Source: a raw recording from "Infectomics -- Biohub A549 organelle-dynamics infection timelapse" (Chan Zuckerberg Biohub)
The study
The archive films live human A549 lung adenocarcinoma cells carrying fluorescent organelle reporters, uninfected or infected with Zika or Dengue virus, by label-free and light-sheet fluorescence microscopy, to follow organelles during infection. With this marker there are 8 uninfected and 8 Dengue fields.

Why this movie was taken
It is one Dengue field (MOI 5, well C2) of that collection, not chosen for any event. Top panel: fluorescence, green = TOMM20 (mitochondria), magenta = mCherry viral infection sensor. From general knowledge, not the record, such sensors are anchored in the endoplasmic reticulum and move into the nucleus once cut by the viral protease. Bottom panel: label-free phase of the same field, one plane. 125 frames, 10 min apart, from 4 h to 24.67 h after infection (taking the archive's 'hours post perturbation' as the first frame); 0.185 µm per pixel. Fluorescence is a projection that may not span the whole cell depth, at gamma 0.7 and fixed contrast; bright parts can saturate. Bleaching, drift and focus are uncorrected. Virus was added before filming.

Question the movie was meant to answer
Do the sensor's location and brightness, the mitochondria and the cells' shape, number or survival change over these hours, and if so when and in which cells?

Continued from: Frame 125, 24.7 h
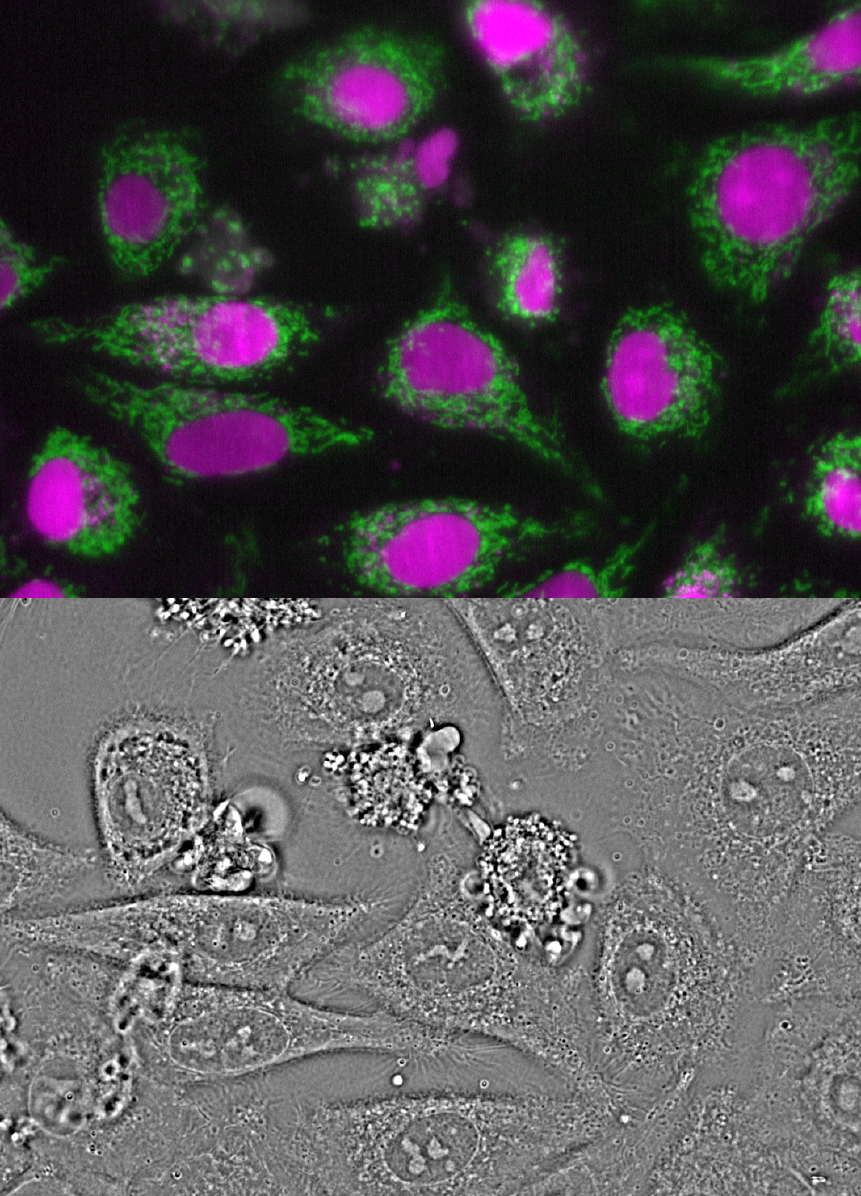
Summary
Dengue RNA is translated at the ER, where the viral protease can release mCherry to enter nuclei; TOMM20 outlines the mitochondria. At 4.0 h the A549 sheet is flat, with tubular mitochondria, sensor puncta and nuclei about half as bright as their perinuclear sensor, as in uninfected fields. The upper-right nucleus overtakes its cytoplasm at about 5.5 h, the oval cell and left-hand spindle cell at 6.3-6.7 h, and nearly all others by about 9 h; most reach half their final brightness at 9-10 h and level off by 13-16 h, at about three to six times perinuclear. Dividing cells dispersed mCherry and reimported it as their nuclei re-formed. Divisions came at 4.3-5.3 h, 9.2-9.5, 10.5-11 and probably 14 h; I recognised none later.

Cells also migrated, respread and changed their contacts. Death then took over: blebbing began in the left-edge daughter at 18.3 h and a slender cell at 20.5 h, followed by the upper-central cell at 23.8 h, its vacuolated neighbour at 24.2 h and probably a top-edge cell from 23.5 h. Their collapse looks apoptotic, but no caspase marker confirms it.

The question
Yes for the sensor: it moves into nearly every nucleus, mainly between 5.5 and 10.7 h (4.0, 7.0 and 10.7 h frames). Nuclei in three uninfected fields stay near half the perinuclear level to the last recorded fluorescence, and two more dengue fields of this well shift as here, so widespread infection, not leakage or accumulation, is the likely cause. A similar reporter moved from about 8 h in other infected cells [PMC9640912]. The brightest nuclei saturate for hours. Survivors keep mainly tubular mitochondria; perinuclear TOMM20 falls by about half, but it also dims in two of three uninfected fields, so bleaching or focus may explain it. Dying cells show dots or clumps. Shape and survival change after 18 h (18.5 and 24.7 h frames); no such death was seen in the uninfected fields, which makes dengue the likely cause. One uninfected field still divides near 24 h, but other fields vary too much to claim arrest. Divisions, deaths and migration across the edges prevent a reliable net count.

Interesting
1. The polygonal cell's daughters, born at 5.0 h, became the slender and upper-central cells, dying about three hours apart, and the left-edge daughter died only four hours after birth, never having spread. Shared infection load, inherited death-protein levels or mitosis during infection could explain this, or chance. I am confident of the lineages, unsure of the cause. Track many sister and unrelated pairs, infected and uninfected.

2. Neither brightness nor onset predicted death. The upper-right cell shifted first and survived; the slender cell reached half its final brightness last among the non-dividing tracked cells, at about 10.7 h, and died second. The compact cell's nucleus stays dim, yet is about five times its faint cytoplasm, so it is a low expresser rather than uninfected. Death may depend on host sensitivity or signals from neighbours. I am confident of the mismatch. Compare nuclear-to-cytoplasmic ratios with NS3 or dsRNA staining and a caspase reporter, using a protease-dead sensor as control.

3. Nucleoli in several survivors, including the top, oval and upper-right cells, look rounder and more compact by 24.7 h, while the central cell's stay lobed. This could mean reduced ribosomal transcription or normal cell-cycle change. Confidence is low to moderate, because focus matters. Measure nucleolar shape in uninfected fields, with fibrillarin staining and nascent-rRNA labelling.

